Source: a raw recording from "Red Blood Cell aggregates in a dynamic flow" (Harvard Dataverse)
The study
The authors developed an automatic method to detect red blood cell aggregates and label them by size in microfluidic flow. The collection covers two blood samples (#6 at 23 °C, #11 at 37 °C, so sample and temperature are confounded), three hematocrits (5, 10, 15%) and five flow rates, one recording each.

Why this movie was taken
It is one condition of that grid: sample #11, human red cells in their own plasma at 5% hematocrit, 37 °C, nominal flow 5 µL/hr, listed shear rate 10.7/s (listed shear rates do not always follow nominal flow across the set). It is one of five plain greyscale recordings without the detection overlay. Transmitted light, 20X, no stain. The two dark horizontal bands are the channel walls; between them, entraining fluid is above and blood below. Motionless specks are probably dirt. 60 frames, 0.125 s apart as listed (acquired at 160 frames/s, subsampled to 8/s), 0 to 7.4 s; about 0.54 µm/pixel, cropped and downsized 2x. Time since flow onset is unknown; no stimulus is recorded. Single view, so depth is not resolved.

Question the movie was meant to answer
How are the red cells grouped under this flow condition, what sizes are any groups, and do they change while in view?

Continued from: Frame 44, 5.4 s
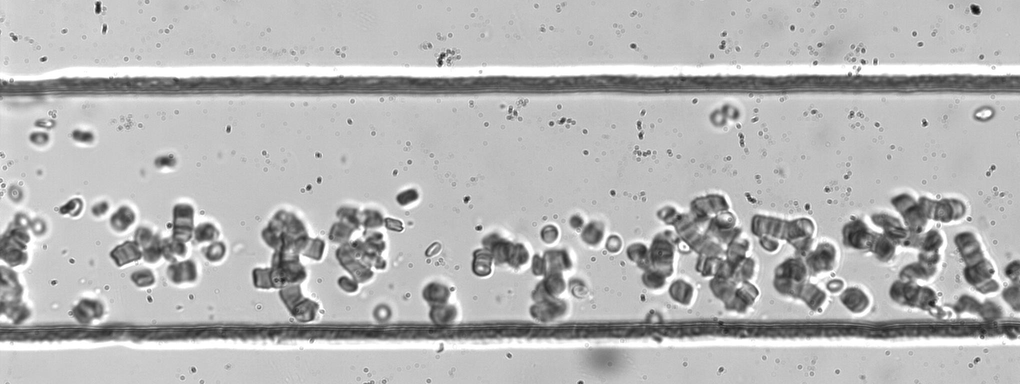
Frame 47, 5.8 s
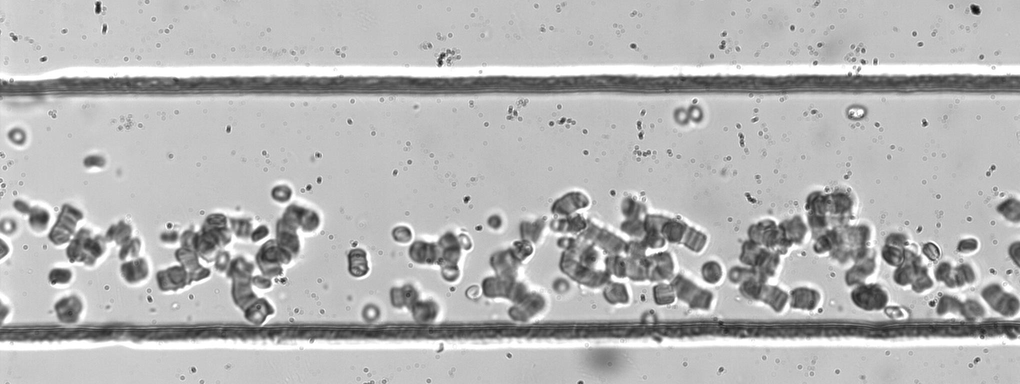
Shear moves stacks from one aggregate to the next, this time by rebuilding an arch near the dense upstream blood. A cross-banded rouleau slides off the slower stacks beneath it by 5.5 s, advances nearly 60 µm in all and comes to lie on the rear of the largest cluster ahead, extending that group to about 80 µm. The stacks it leaves are overtaken by leading stacks of the next cluster upstream, which advance about 50 µm. These still touch their parent at 5.6 s, but by 5.8 s a narrow plasma slit is opening behind them, so they seem to be changing partners.

Farther downstream, a tall cluster shears over, its top advancing about 45 µm and its foot about 25 µm, as faster stacks pile onto its rear. A short stack at the front of a small group pulls ahead at about 175 µm/s, matching single cells that pass uncaptured. Its earlier contact was probably overlap in depth. Exchange continues without clear net growth.

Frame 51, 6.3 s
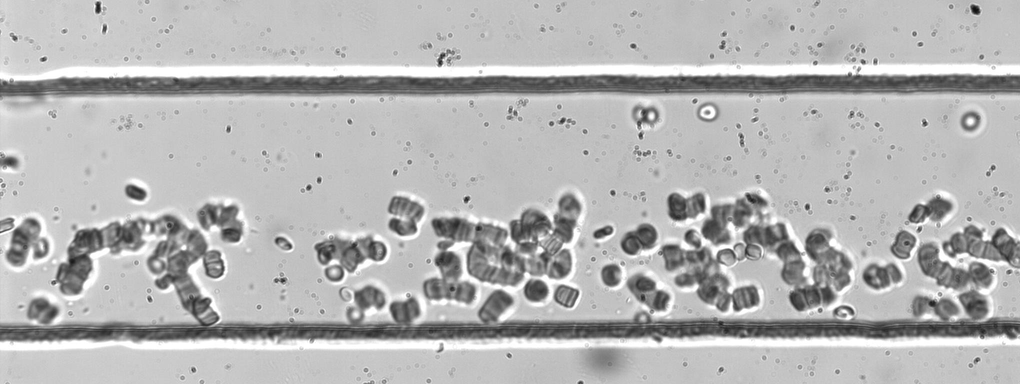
Shear separates the upper stacks from two aggregates, while a chain farther downstream stays connected. The stream is losing speed again: a disc in the entraining fluid falls from about 175 to 150 µm/s. In the upstream cluster, the stacks I thought were changing partners do not stay: they advance about 63 µm and clear the slower stacks beneath between 6.0 and 6.1 s, so that contact was brief or overlap in depth. A cross-banded stack behind them advances about 76 µm and also comes free. The largest cluster's front stack advances about 88 µm, opening a gap of several micrometres. A neighbouring upper stack moves only about 34 µm and ends up at that cluster's rear, so height alone does not set speed; it is probably in a slower plane.

A disc passes a wall-side rouleau uncaptured, and three ring-like cells cross the plasma space together at about 160 µm/s, possibly loosely joined.

Downstream, the arch lengthens to nearly 90 µm, its front advancing about 53 µm and its rear foot about 27 µm. It still looks continuous, so its joints probably slide or straighten before yielding.

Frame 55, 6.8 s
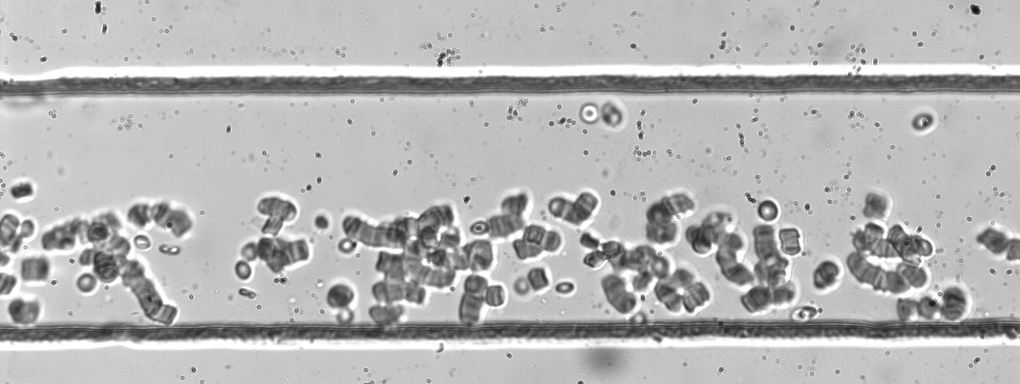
Shear opens the large cluster upstream while its rouleaux hold, even as the stream keeps losing speed. Its cross-banded upper stack advances about 37 µm, against about 30 µm for the curved rouleau behind it and 26 µm for the stacks at the wall. Plasma separates the two rouleaux by 6.5 s, and the gap then widens to about 5 µm. The lower stacks stay together and fold into a small rosette, so some joints between rouleaux pivot rather than fail.

The next cluster downstream, its upper front moving about 46 µm, overruns a wall-side stack moving only 11 µm, so its apparent extension to the wall may be overlap. The leading arch finally yields: its front limb now looks separate, while its rear rouleau stays attached.

The ring-like cells run over the upstream cluster's lower stacks, apparently uncaptured. In the entraining fluid, a disc moving about 64 µm crosses a cell moving 18 µm at the same height, overlapping it at 6.6 s and clear by 6.8 s; it has slowed to near 120 µm/s. This crossing strongly supports shear through the depth, so projected contacts can mimic aggregation.

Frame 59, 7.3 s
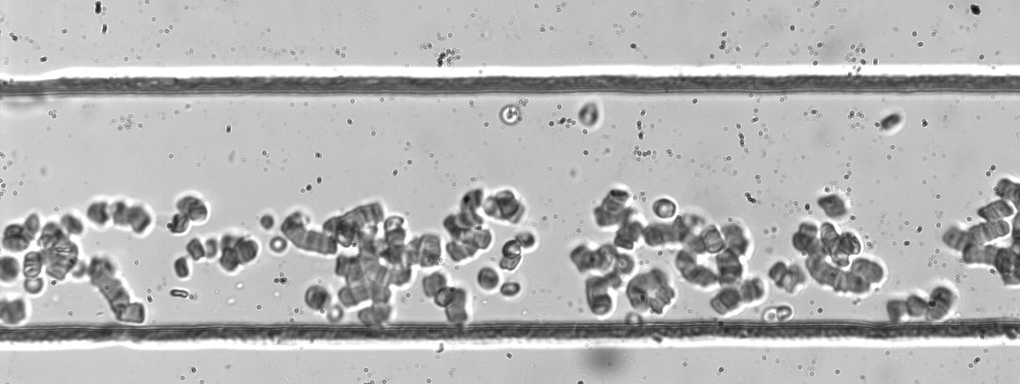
The slowing that has been under way for more than a second now steepens, further easing the shear that pulls aggregates apart. A disc in the entraining fluid drops from about 95 to 65 µm/s, and one atop the blood layer from about 140 to 85. Slower cells lose speed too, so the drive itself probably weakens.

Rearrangement continues. The upright rouleau closes on the curved rouleau ahead by 7.1 s, and with stacks leading it they enclose a plasma space in a group apparently 80 µm long. A faster short stack overlies the upright rouleau at 6.9–7.0 s and emerges between the two, so part of this link may be overlap. The cup-shaped group upstream advances as one, about 22 µm, keeping its curve. Lower speed should favour such contacts, but this is too brief to show growth. Downstream, a mushroom-shaped stack still outruns its neighbour, about 45 against 24 µm.

The ring-like cells, apparently the same ones, emerge uncaptured ahead of the lower stacks. They pass a darker cell (roughly 50 against 33 µm), so that cell's apparent contact is probably overlap. Many sizes persist.

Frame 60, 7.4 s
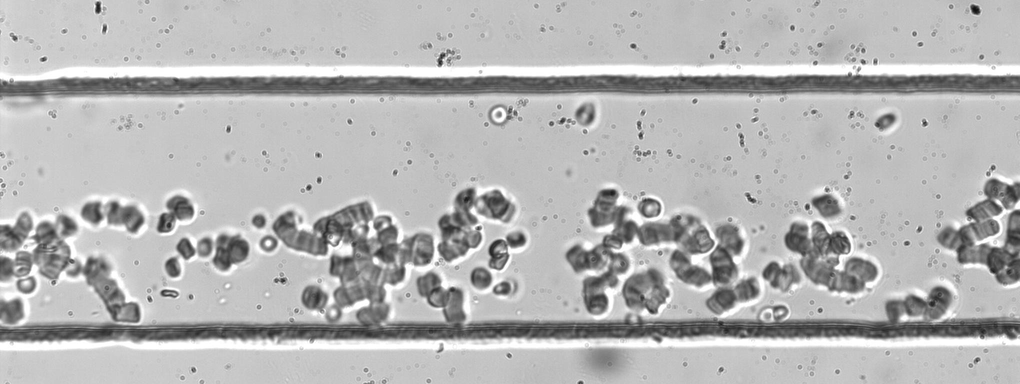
The flow keeps slowing, so aggregates mostly deform rather than break in this last eighth of a second. The disc in the entraining fluid drops from about 65 to 48 µm/s and one atop the blood layer from about 85 to 60, though both estimates rely on the listed frame spacing.

The broad branched cluster leans forward as one: its upper rouleau advances about 5 µm, its middle about 3 and its wall-side foot under 1, yet no new gap crosses it. This is an in-plane gradient below 1/s, probably gentle enough for its joints to slide or pivot.

Just upstream of it, a cup-shaped pair advances about 7 µm and largely clears a neighbour moving 5, so that overlap was probably passing. A small disc likewise slides partly off a wall-side stack.

Single cells, short rouleaux and large branched groups coexist to the end. Stacks were exchanged throughout, without demonstrable net growth.

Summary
Human red cells carried in their own plasma stick face to face as rouleaux, and rouleaux join side to end into branched clusters. Known from other work, plasma proteins such as fibrinogen drive this weak, reversible adhesion. Flow works both ways here: neighbouring cells moving at different speeds collide, and the same differences pull groups apart. At 0.0 s single discs, short stacks and clusters up to roughly 120 µm already coexist. The largest cluster stretches, cleaves and splits by 1.6 s. An arching group about 120 µm long forms at 1.9 s and parts by 2.3 s. A group containing a long upright rouleau spans about 75 µm from 3.3 s, then breaks at a narrowed joint by 4.5 s, while the rouleau itself stays whole. Stacks keep changing partners through 6.8 s. The flow is not steady: wall-side cells speed up from about 32 µm/s at 1.0 s to 55 near 2.1 s, fall to 23 by 4.5 s, recover to 28 near 5.2 s, then decline to about 12 at the end. Cells at all heights share these swings, and two other recordings of the set show similar ones, so the drive probably varies. In the last slow moments the broad branched cluster leans without opening a new gap. Large and small groups persist to the end.

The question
Partly answered. Red cells are strongly grouped despite 5% hematocrit. Sizes run from single discs through short stacks and rouleaux about 35 µm long to branched groups of 75–120 µm in projection (0.0, 1.6, 3.8, 5.4 and 7.4 s); the listed scale makes sharp discs 10–12 µm wide, so these lengths may be about a quarter too large. Groups do change in view: splitting is clearest at 1.0, 1.6, 2.3 and 4.5 s, in fast and slow flow alike. Growth is less certain, because many apparent contacts come apart and cells at different depths overlap. The area-weighted mean outline of groups in view falls by about half between the first second and 2.5–3.7 s and does not climb back to its starting value. Less cell area is then in view and large groups have left, so this is not evidence of break-up alone. I see exchange without net growth. One recording cannot separate the effects of shear, temperature or donor; in the group's related study, aggregate size at 5% hematocrit was not strongly correlated with shear rate [PMC6053157].

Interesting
1. Joints between rouleaux usually fail before stacks do. Broad face-to-face contact probably holds better than side-to-end contact, though joints may also bear more load. Moderately sure. Test: pull both contact types apart with optical tweezers in the same plasma.

2. Slow stacks beside the wall are repeatedly overrun, and some groups straddling them tear (2.3, 4.5 s). They could seed collisions or act as brakes, but many contacts may be overlap. Sure of the speed differences, unsure of capture. Test: image through depth at high speed, and compare contact lifetimes with non-adhesive cells in protein-free buffer containing a little albumin.

3. Many single discs cross clusters uncaptured, some near 160–250 µm/s (1.9, 4.6, 6.3 s). Most likely they travel in another plane: the fastest, about 20 µm from the wall, implies roughly 10/s there, near the listed shear, while aggregates move far more slowly. Settling of aggregates out of the mid-plane could explain this, but that is a guess. Test: track depth first, then compare single cells and aggregates in the same plane.

